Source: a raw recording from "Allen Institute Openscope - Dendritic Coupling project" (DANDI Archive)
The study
The authors image distal apical dendrites and cell bodies of pyramidal neurons together in awake, head-fixed mice on a running wheel, to test predictive-coding ideas. Mice were habituated to visual sequences and movies whose patterns were later violated.

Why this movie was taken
It is one of many recordings in the collection, not chosen for what it shows, and may be uneventful. Female mouse 655580 (Rbp4-Cre;Camk2a-tTA;Ai93, 110 days old), anteromedial visual area; layer 5 pyramidal neurons express GCaMP6f (brighter when calcium rises). Two-photon planes recorded simultaneously: left, nominal depth 18 µm, aimed at apical dendrites; right, 343 µm, aimed at cell bodies. Bright cells can ghost between panels. Contrast is fixed but set separately for each panel (gamma 0.7), so brightness cannot be compared between panels. Motion-corrected and denoised; three raw frames (9.5 Hz) averaged per frame, about 0.3 s each; 160 frames, 50.12 s, an excerpt of a longer session. Scale not recorded. Natural movies, with 1 s blanks between: 'worms' reversed then forward 0.7–9.7 s; 'flower' reversed then forward 10.7–19.7 s; 'flower' forward 20.7–29.7 s; 'Touch of Evil' forward 30.7–39.7 s; 'flower' reversed 40.7–49.8 s. Running speed averaged 0 cm/s except 1–2 cm/s at about 35–42.5 s.

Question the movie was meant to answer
Does coupling between apical dendrites and somata depend on how well visual input matches predictions?

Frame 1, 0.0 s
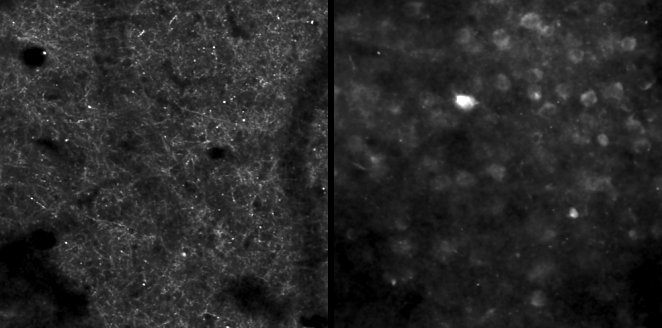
Layer 5 pyramidal neurons span the cortical depth. Each soma sends an apical dendrite up to branch into a tuft in layer 1. From other work, feedback from higher areas and thalamus arrives largely on the tuft, while feedforward and local input mostly reaches basal and proximal dendrites near the soma. Backpropagating spikes and dendritic calcium spikes can link the two zones. The experiment asks whether that link changes when natural movies match or break what the mouse has learned.

GCaMP6f fills a dense mesh of thin processes in the superficial plane, mostly tuft branches with bright puncta, though these cells' axons may contribute. The dark round gaps and broad bands are probably blood vessels or their shadows. In the deep plane, many somata form dim rings, because the indicator is largely kept out of the nucleus and resting calcium is low.

The mouse is still and the screen is blank, so most somata look quiet. One soma is far brighter, its signal extending into the base of a process, and a smaller one is also bright. They may be firing, but a single frame cannot separate high calcium from heavy indicator expression or an unhealthy, nucleus-filled cell; a decay over the next seconds would favour activity.

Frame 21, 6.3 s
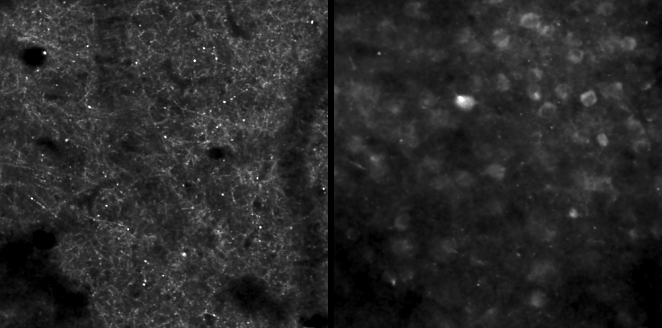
The brightest soma is firing in bursts, not merely carrying a heavy load of indicator. Its calcium falls over the first 3 s apart from a small bump at 0.9 s, surges from 3.5 s to a peak at about 4.1 s, when its proximal processes light up too, then loses half of that within about 2 s. The smaller bright cell mostly fades after one brief rise at 1.9 s, consistent with recovery from earlier activity.

At 5.4 s, while the worms movie plays, a block-shaped soma and another at the far side of the field brighten and then fade. Most neighbours stay quiet, so firing is sparse; one pass cannot show that the movie drove it.

In the tuft plane, calcium rises in isolated puncta and short branch segments rather than across the mesh. One short, thick segment brightens at 0.9 s, is dark by about 2 s and lights again at 3.8–4.1 s. Its two peaks fall on the brightest soma's bump and surge, so it is probably that cell's tuft, invaded by backpropagating spikes. No connecting trunk is visible, and two matches could still be chance.

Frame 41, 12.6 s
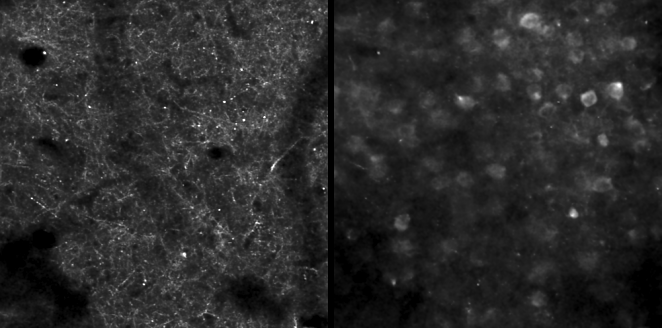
The active set of layer 5 neurons turns over in brief group events, and calcium now fills whole tuft branches instead of isolated spots. The brightest soma decays steadily, so much of its earlier brightness was activity. At 7.6–7.9 s several scattered somata flare together with little tuft counterpart. In mouse V1, about 40% of layer 5 somatic events fade before reaching the tuft (PMC6974354). The block-shaped soma fires separate transients near 7.6, 10.1 and 11.3 s, and its triangular neighbour peaks at 9.5 and 12.0 s.

At 9.8 s, just after the worms movie ends, tuft branches flash at several sites while the small bright cell and others begin to fire. The small cell peaks in the blank, so firing does not need a movie on screen, although a response to the offset is possible.

About 1 s into the reversed flower movie, at 11.7 s, several separated tuft segments light up together and largely fade by 12.0 s. A diffuse glow rises in the deep plane in the same frame, so their parent may be a soma just out of focus; the triangular neighbour, peaking a frame later, is another candidate. At 12.3–12.6 s a thicker, tapering process brightens elsewhere.

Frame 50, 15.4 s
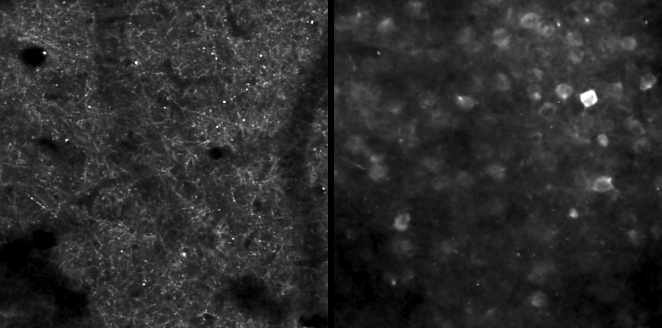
Layer 5 calcium rises in two separate episodes, each involving several structures at once. From 12.9 s, peaking at 13.2 s, tuft branches flash together, including a forked segment beside a vessel, and largely fade by 13.6–13.9 s. Several are the branches that lit at 11.7 s, and the diffuse deep-plane glow returns with them, again strongest at their peak. Two matched events make an out-of-focus soma at that spot a good candidate parent. An in-focus soma also brightens at 13.2 s but stays high at 13.6 s, when the branches are dark, so it matches less well.

After a lull, the block-shaped soma starts to rise at 15.1 s, and at 15.4 s a round neighbour, a soma with visible processes and several others brighten within one 0.3 s frame, suggesting shared input. The tuft plane shows only a few brighter puncta, so these spikes may have invaded tufts weakly, or the tufts lie elsewhere. If reversed and forward halves are equal, the switch falls near 15.2 s; the block-shaped soma also fired at 5.4 s, just after the worms midpoint. Two coincidences only hint at a response to the reversal.

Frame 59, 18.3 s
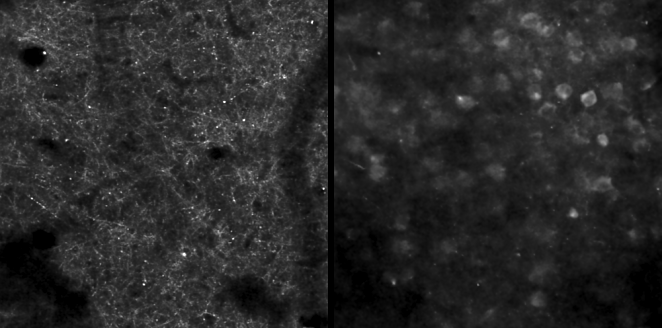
The shared burst ends, and layer 5 somata drop out at different times, so a common onset did not mean a common firing pattern. Calcium in the soma with visible processes and in one at the field's edge peaks at 15.8 s, then falls clearly by 16.4 s, as after a brief burst. The block-shaped soma stays at the display's ceiling through 16.4 s and drops only by 17.0 s, so it probably fired longer. Its round neighbour dips slightly, brightens again at 17.0 s, then fades, which suggests renewed spiking. A soma across the field peaks later, at 16.4 s, and another rises weakly around 17.7 s.

By 18.3 s most are dim although the forward flower movie is still playing, so any shared drive was transient. In the tuft plane, a short segment beside a vessel brightens at 15.8–16.4 s and then fades, but no widespread branch flash accompanies the somatic peak. Strong somatic firing therefore had little visible counterpart in the sampled tufts, though their parent cells may lie elsewhere.

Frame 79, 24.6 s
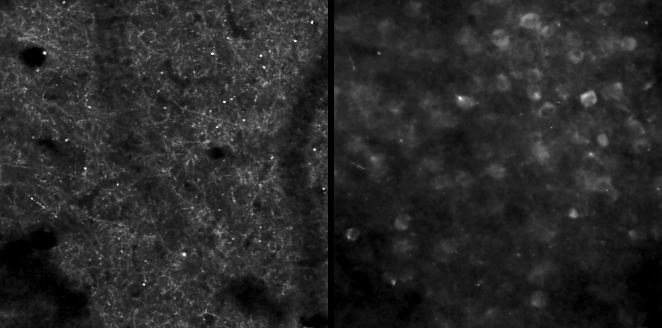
Layer 5 activity falls almost silent, then returns in smaller groups than the 15.4 s burst. The block-shaped soma and its round neighbour lose calcium through the end of the movie and into the blank, and the neighbour stays dim. Forward flower playback restarts at 20.7 s, and many tuft puncta brighten at 20.8–21.1 s while most somata stay quiet; this could be a visual onset response in dendrites or axons, but it is one trial. An angular soma just below the block-shaped one fires twice, at 21.4 and 22.1 s. A short tuft segment flashes at 22.7 s with no clear somatic rise.

At 23.0 s several somata rise in the same frame. A large ring-shaped one near the upper edge peaks at 23.3 s, as a few tuft segments light up and linger to 23.6 s. The block-shaped soma climbs weakly with this group, then fires strongly at 24.0 s together with a distant soma in the lower field, without a comparable tuft flash. It was quiet for the first 2 s of the movie, so the start of forward playback does not trigger it. Backpropagation could link the 23.3 s group to the tuft, but no trunk is visible. By 24.6 s other somata have joined, and a diffuse glow suggests an active cell out of focus.

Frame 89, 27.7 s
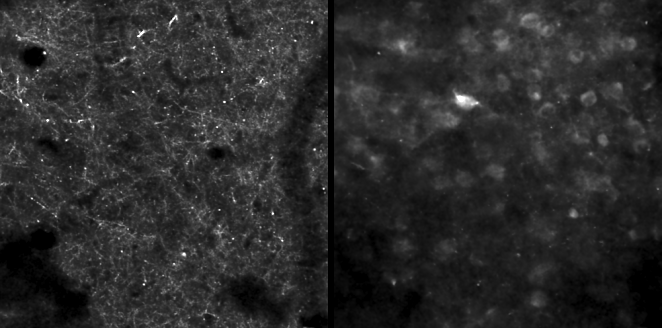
Layer 5 firing subsides for about 2.5 s, then several cells and tuft branches light up together. Two somata near the field's lower edge lose most of their calcium by 25.2 s, and the block-shaped soma dims more gradually, as expected when spiking stops. At 26.2 s a single tuft segment flashes and is gone by 26.8 s. The out-of-focus cell also brightens, starting a frame earlier, making it one possible parent, though a local dendritic event would look similar.

Between 27.4 and 27.7 s the long-quiet brightest soma bursts again, filling its proximal processes with calcium. The short, thick tuft segment that lit with its burst at 4.1 s lights again, after staying dark while the soma was silent. That repeat makes it this cell's most likely tuft branch, joined by backpropagating spikes or a tuft calcium spike. A blurred neighbour with a thin process and another soma brighten too, while further segments flash along at least two separate paths; those could belong to any of the three. The forward flower movie is mid-play and the mouse still, so grouped firing needs neither a playback reversal nor running.

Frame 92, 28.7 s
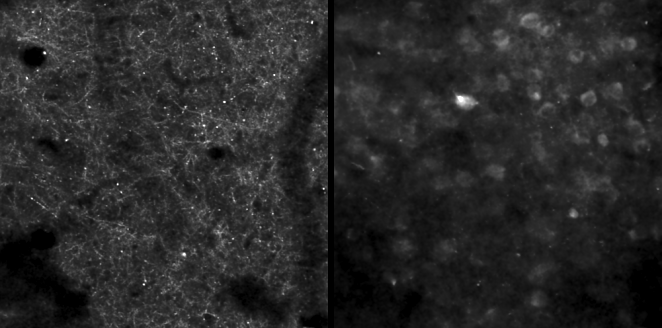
The grouped burst ends without a successor, and calcium clears from the tuft branches before it clears from the brightest soma. The flashing tuft segments are still visible at 28.1 s, mostly gone by 28.4 s and back in the mesh by 28.7 s. The soma near the field's edge fades as quickly. The blurred neighbour and its thin process also dim, while the brightest soma declines more slowly and its proximal processes fade back toward the cell body.

Thin dendrites have more membrane per volume, so they usually clear calcium faster than a soma. The brightest cell may also have fired longer, and its heavy indicator load could buffer calcium and slow the decay. The different time courses therefore neither support nor rule out a shared parent cell.

Scattered puncta stay bright in the tuft plane, but no new branch lights up. The forward flower movie is still playing, so the drive behind this burst, whatever its source, was brief.

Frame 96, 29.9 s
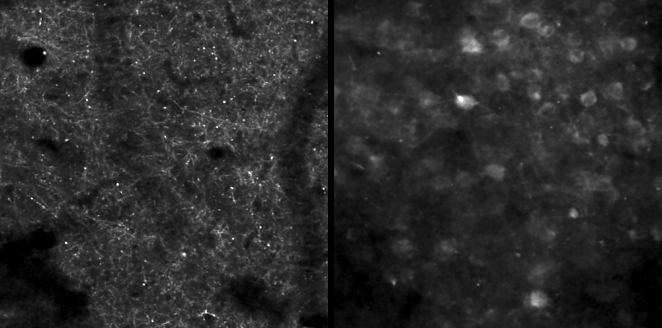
A widespread tuft event comes before the clear somatic firing, not with it. At 29.0 s calcium rises in a long tuft branch, a curved segment and a diagonal segment, and by 29.3 s these are joined by short, thick pieces across the tuft plane. Most fade at 29.6 s and are gone by 29.9 s. Some of the late pieces are branches that flashed at 11.7 and 13.2 s, and the same diffuse deep-plane glow returns weakly at 29.3–29.6 s, which strengthens an out-of-focus soma as their parent. A separate faint glow among blurred somata on the other side of the field also peaks at 29.3 s. The first branches thus probably belong to other cells, so at least two tufts are likely involved. In mouse V1 nearly every tuft event is also seen at the soma (PMC6974354), so unsampled parents are more likely than purely dendritic spikes.

A soma above the brightest cell starts brightening at 29.6 s and strengthens by 29.9 s, when the lower-edge soma also lights up and a small forked tuft segment flashes. That second pairing fits somatic-tuft coupling, but remains coincidental. The flower movie ends around 29.7 s; the first soma's rise seems to start too early to be an offset response. The brightest soma holds steady.

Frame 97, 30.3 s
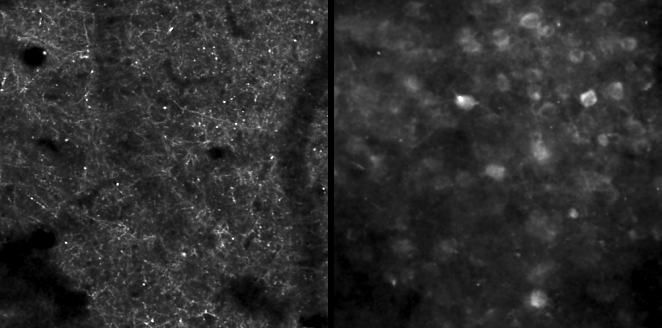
Layer 5 firing passes to a different and larger set of cells within one 0.3 s frame, during the blank after the flower movie. The soma above the brightest cell loses most of its calcium, so its firing was brief; GCaMP6f can fall this fast after a few spikes. The block-shaped soma brightens again, mostly as a ring of cytoplasm. A blurred soma below and between it and the brightest cell appears almost from background, probably just out of focus, and an angular soma beside that one strengthens. A diffuse rise that began at 29.9 s covers the whole deep plane, suggesting many active cells and processes out of focus. The lower-edge and brightest somata hold steady.

In the tuft plane, calcium rises in several new short segments, widely spaced, while the forked one dims. Somatic and tuft onsets now fall in the same frame, unlike at 29.0 s, which fits backpropagation, but several candidate parents leave the pairing open. These onsets could be a response to movie offset or spontaneous firing. The block-shaped soma also rose just after the worms movie ended, but only dimmed in the blank before this showing, so offset alone does not reliably drive it. The mouse is still, so running does not explain the broad rise.

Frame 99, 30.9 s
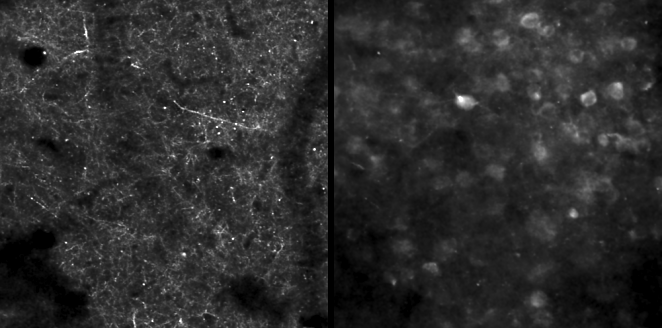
Tuft branches take over as several somata fall silent, around the time Touch of Evil starts at about 30.7 s. The angular soma loses most of its calcium by 30.6 s, and the lower-edge and blurred somata also fade by 30.9 s, so their firing was brief. The block-shaped soma's triangular neighbour, not the round one that fired at 15.4 s, brightens further at 30.6 s and holds.

Two tuft segments beside the round vessel and short pieces at the tuft plane's lower edge brighten at 30.6 s and stay bright. A long, thin branch then fills along its length at 30.9 s, as a winding process in the deep plane and a faint soma near its lower edge also light up. The triangular neighbour's firing could have invaded the first branches and the deep-plane cells the long one, but local dendritic spikes fit too. The 30.6 s frame lies too close to movie onset to call its changes visual responses; those at 30.9 s are better placed, but one trial cannot exclude spontaneous firing.

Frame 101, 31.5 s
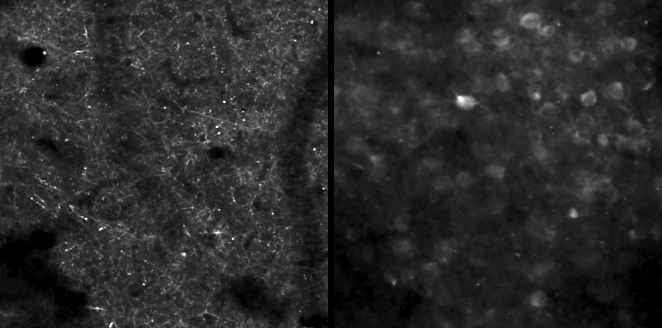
Tuft activity moves to a new site while the sampled layer 5 somata quieten, so the two compartments again look out of step. By 31.5 s, about 0.8 s into Touch of Evil, several roughly parallel, beaded segments light up beside the large vessel shadow, with short pieces farther off and at the tuft plane's lower edge. No soma brightens with them. Their parents probably lie outside the deep plane, or these are dendritic events with little somatic output; the beading means active axons are also possible.

Meanwhile, earlier activity decays. The long, thin branch loses most of its calcium by 31.2 s, while the winding deep process holds until then and fades by 31.5 s. The segments by the round vessel follow that later course, as the block-shaped soma's triangular neighbour dims progressively. That similarity keeps the triangular cell a candidate parent, but shared decay is weak evidence. The diffuse deep-plane glow and the faint lower soma also fade, so any response to movie onset was brief.

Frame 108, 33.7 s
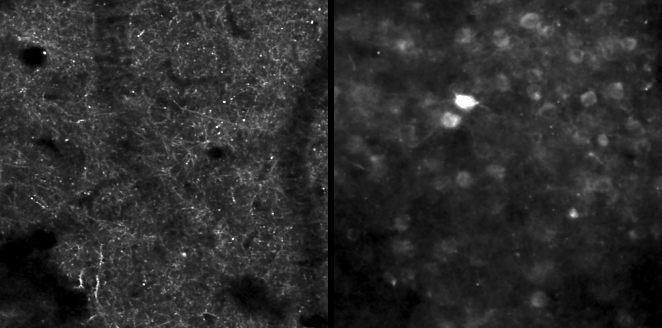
The brightest layer 5 neuron bursts again, and a neighbour touching it in the image follows more than a second later, so adjacency does not impose shared firing. The first cell's calcium climbs from 31.8 s and by 32.2 s fills its proximal processes. These dim by 32.8 s, so the burst has probably eased, although the soma stays at the display ceiling. The short, thick tuft segment that lit with its bursts at 4.1 and 27.7 s rises and falls in the same frames, a further match, so this cell is very probably its parent. Other short segments light with it.

At 33.4 s the neighbour emerges from near-background within one frame, just as two roughly parallel tuft branches light up by the large dark vessel area; the branches strengthen by 33.7 s. A soma above the brightest one starts at 33.1 s and is fading by 33.7 s, so it matches less well. The neighbour rose at 27.7 s too, about a third as strongly, and these branches stayed dark. Either weak firing fails to invade the tuft, or an unseen cell is the parent. The mouse is still, so running does not explain it.

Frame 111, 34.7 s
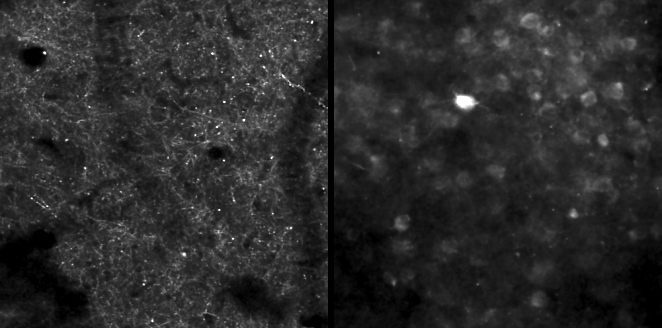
The brightest soma fires again while its neighbour's burst ends. The first soma stays near the display ceiling, which hides part of the change, but its bright area expands at 33.7–34.0 s, and the short, thick tuft segment paired with it lights up once more at 34.0 s and is nearly gone by 34.7 s. The tuft branch thus follows even a renewed burst on top of raised somatic calcium, which supports spikes invading it each time.

The neighbour dims by 34.0 s and has lost most of its calcium by 34.4 s, while the two parallel tuft branches fade over the same frames, slightly faster. Matching onset and offset fit a brief burst shared by soma and tuft, though an unseen parent could produce the same timing.

A soma in the lower part of the deep plane brightens at 34.0 s, peaks at 34.4 s and is falling by 34.7 s, with no clear branch flash alongside it. A tuft branch crossing the edge of the long vessel shadow begins to fill at 34.4 s and is bright by 34.7 s, as a diffuse glow appears in the deep plane. An out-of-focus cell could be its parent. Running is reported only from about 35 s, so it is an unlikely trigger.

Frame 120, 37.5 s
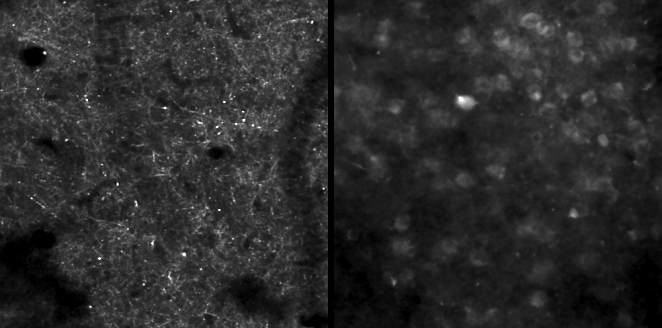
Layer 5 activity stays sparse as slow running begins at about 35 s, with no field-wide calcium rise yet that would suggest a strong arousal effect. The brightest soma finally drops below the display ceiling, so its burst has ended. The branch at the vessel shadow's edge is dark by 35.3 s, as after a brief event. The soma in the lower deep plane, which had dimmed by 35.0 s, fires a second time at 35.3 s and fades by 36.3 s. At 35.6 s a soma near the opposite edge flashes, then dims, and a ring-shaped one peaks at 36.3 s.

Above the small round vessel, a row of puncta appears at 35.9 s and persists to 37.5 s. Its beading and duration could mean repeated firing in an axon, or separate hot spots along a dendrite. By 37.5 s, short tuft segments light up at several separate sites, while a few somata and a diffuse glow strengthen in the deep plane. Backpropagation could link them, but the parents are uncertain. Running, movie content and spontaneous firing cannot be separated here.

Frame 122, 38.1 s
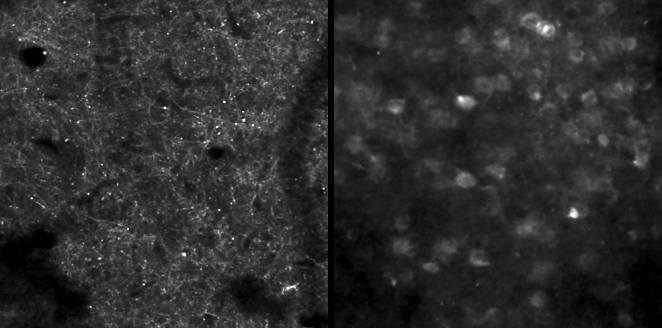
Layer 5 firing spreads to a group of scattered somata, while the tuft plane, active at several sites before, narrows mostly to one. By 38.1 s at least five cells have brightened, largely within one 0.3 s frame: one near the upper edge, which led by a frame, two flanking the brightest soma (one beside it, one below), one lower down and one at the field's edge. A shared onset among separated cells suggests common input, though chance overlap is possible. The diffuse glow peaks earlier, at 37.8 s, and is already fading, so its source fired before the group.

The tuft segments lit at 37.5 s persist weakly at 37.8 s and are mostly gone by 38.1 s. A new short, thick cluster in the corner beyond a dark vessel area starts at 37.8 s and strengthens by 38.1 s. The small, compact soma starts and climbs in the same frames, so it could be the parent, but it fired more strongly at 10–11 s without this cluster lighting. Most of the firing somata have no visible tuft counterpart. Slow running and mid-movie content coincide here, so the trigger remains unresolved.

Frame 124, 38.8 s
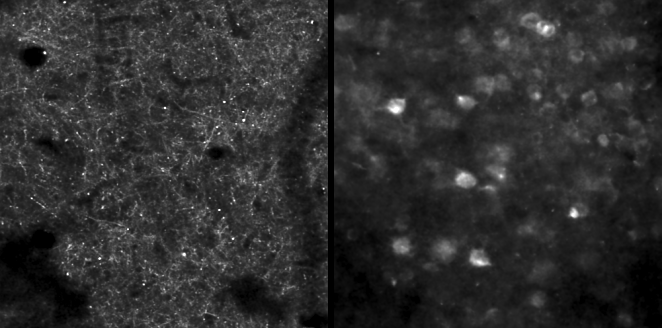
Layer 5 firing continues and broadens in the deep plane, while the clearest tuft event ends. The soma beside the brightest one keeps gaining calcium and is strongest at 38.8 s, and the one below climbs more gradually. The lower soma with a short process jumps by 38.5 s and then holds. Two neighbours of that cell, one blurred, also rise, and a new diffuse glow appears near the field's middle by 38.8 s. Meanwhile the brightest soma and the one at the field's edge dim. These staggered courses suggest that any shared input at 38.1 s recruited cells for different durations.

The tuft cluster in the corner fades sharply by 38.5 s and is gone by 38.8 s, while the small, compact soma stays high, so their decays do not match. No comparably strong branch flash accompanies the rising somata. Instead the tuft mesh as a whole brightens modestly, along with the background of the deep plane. Many weakly active tufts and processes would look like this while the mouse runs slowly, though a small change of focus could add to it. A short deep-plane process brightens steadily, but its owner is unclear.

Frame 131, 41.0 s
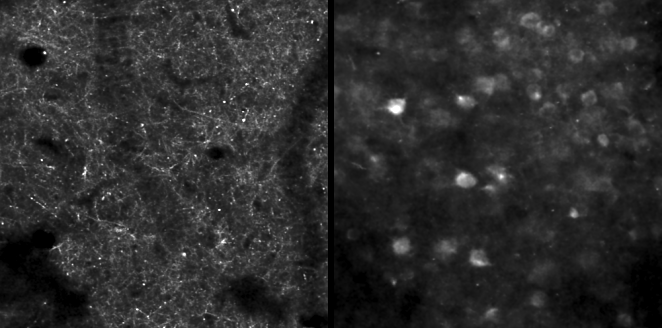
Layer 5 activity reaches its broadest and most sustained phase as Touch of Evil ends, and the tufts flash at many sites twice. At 39.1 s more than twenty tuft segments light up within one frame, as two adjoining, blurred somata jump and several others rise. Most of the segments are dark again by 39.4–39.7 s. So wide a spread needs several tufts, joined to active somata by backpropagation or dendritic spikes.

The upper-edge soma and the diffuse glow fade, but most of the recruited group does not. The soma beside the brightest one, the one below it and two lower ones stay high until 40.3–41.0 s, across the movie's end and the blank, so they probably fired repeatedly for over 2 s. The diffuse rise in both planes persists too. The mouse runs fastest here, about 2 cm/s; in V1, locomotion raises both somatic and tuft calcium (PMC6974354), but one bout cannot show cause.

At 40.7 s another set of separated segments flashes, including a curved one and pieces near the lower vessel area, and most are dimmer by 41.0 s. A soma with a bright spot brightens in the same frame, along with its side process, making it one possible parent. This onset is too close to movie start, around 40.7 s, to call it a visual response.

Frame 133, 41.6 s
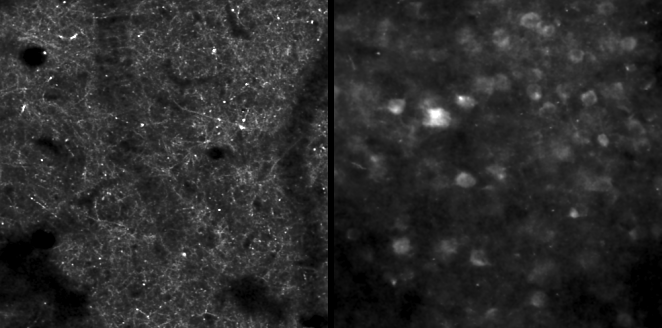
The sustained group of layer 5 somata finally winds down about 0.9 s into the reversed flower movie, while another cell bursts with its own set of tuft branches. The soma beside the brightest one, the one below and the lower pair all lose calcium steadily from 41.0 s, as after firing stops. The segments lit at 40.7 s are mostly dark by 41.3 s. The soma with the bright spot and its side process fade more slowly, so that cell remains only a possible parent.

A blurred soma next to the fading one, slightly raised at 41.3 s, becomes the brightest cell by 41.6 s. In that same frame short segments light up at several separate tuft sites, including near the round vessel. Backpropagating or dendritic calcium spikes could join them, but the wide spread may mean several parents.

Separated tuft segments also flashed about 1 s into the first reversed flower showing, at 11.7 s. The strongest branches then were different ones and stay dark now, so the similar latency is not a repeated response of the same dendrites. The running bout is also only in this showing.

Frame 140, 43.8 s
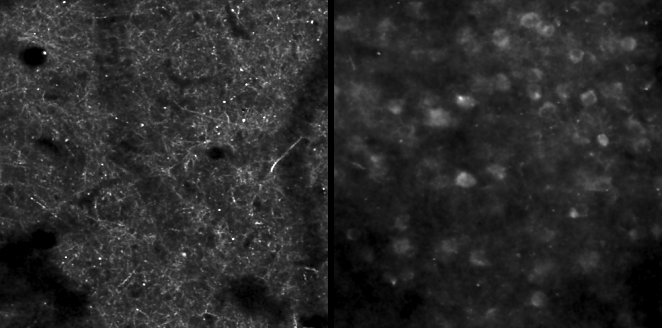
The blurred soma that burst at 41.6 s fires a second, smaller burst, and its tuft follows in proportion. Its calcium holds until 41.9 s, falls until 42.9 s, and rises again more weakly at 43.2 s. Three widely separated tuft segments that lit with the first burst fade by 42.2 s and re-light together at 43.2 s, at roughly a third of their first strength. Repeated, graded timing makes them good candidates for this cell's tuft, invaded less fully by the weaker burst.

A compact soma in mid-field climbs at 43.2 s and peaks at 43.5 s, when a long, straight process fills beside the long vessel shadow, along with separated tuft segments. By 43.8 s the soma and most short segments have dimmed, while the long process is still bright. The pairing is weak: the same process filled at 12.3–12.6 s while this soma was silent, so another cell is probably its parent.

That earlier filling came 1.6–1.9 s into the first reversed flower showing, against 2.8 s now, so the repeat is not locked to one moment in the images. Running is apparently over.

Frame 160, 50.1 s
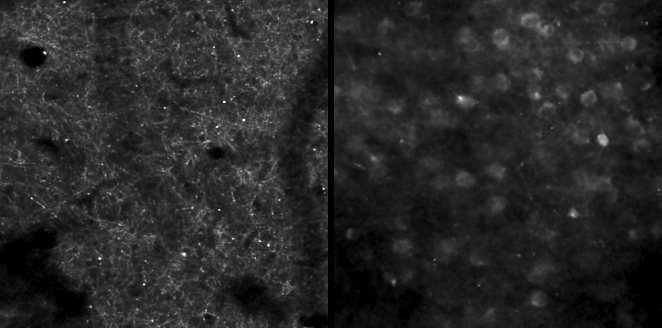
Cells of the group that fired from 38 to 41 s fire together again, now with the mouse still, so running is not required. At 46.0 s the mid-field soma, its neighbour with the curved process and a lower soma brighten, with no comparable tuft flash; the long process stays dark too. At 47.0–47.6 s the mid-field soma, the one across the field and another lower soma join in. Thick tuft segments light up at several sites at 46.7–47.0 s and are dark by 47.9 s, when a different tuft group and two blurred somata brighten.

The blurred soma that burst at 41.6 s rises a third time at 44.4 s, more weakly, and its candidate tuft segments stay dark, as if small events fail to reach the tuft. The brightest soma's paired segment flickers at 47.6 s, one frame before a small somatic rise.

Most firing has subsided by 49.2 s, but one compact soma stays raised to the end. At 49.5 s the segments beside the round vessel that lit at 30.6 s flash again. The triangular soma does not rise this time, which weakens it as their parent. A faint blurred soma appears in the blank. Without traced parents, coupling and its dependence on prediction remain unresolved.

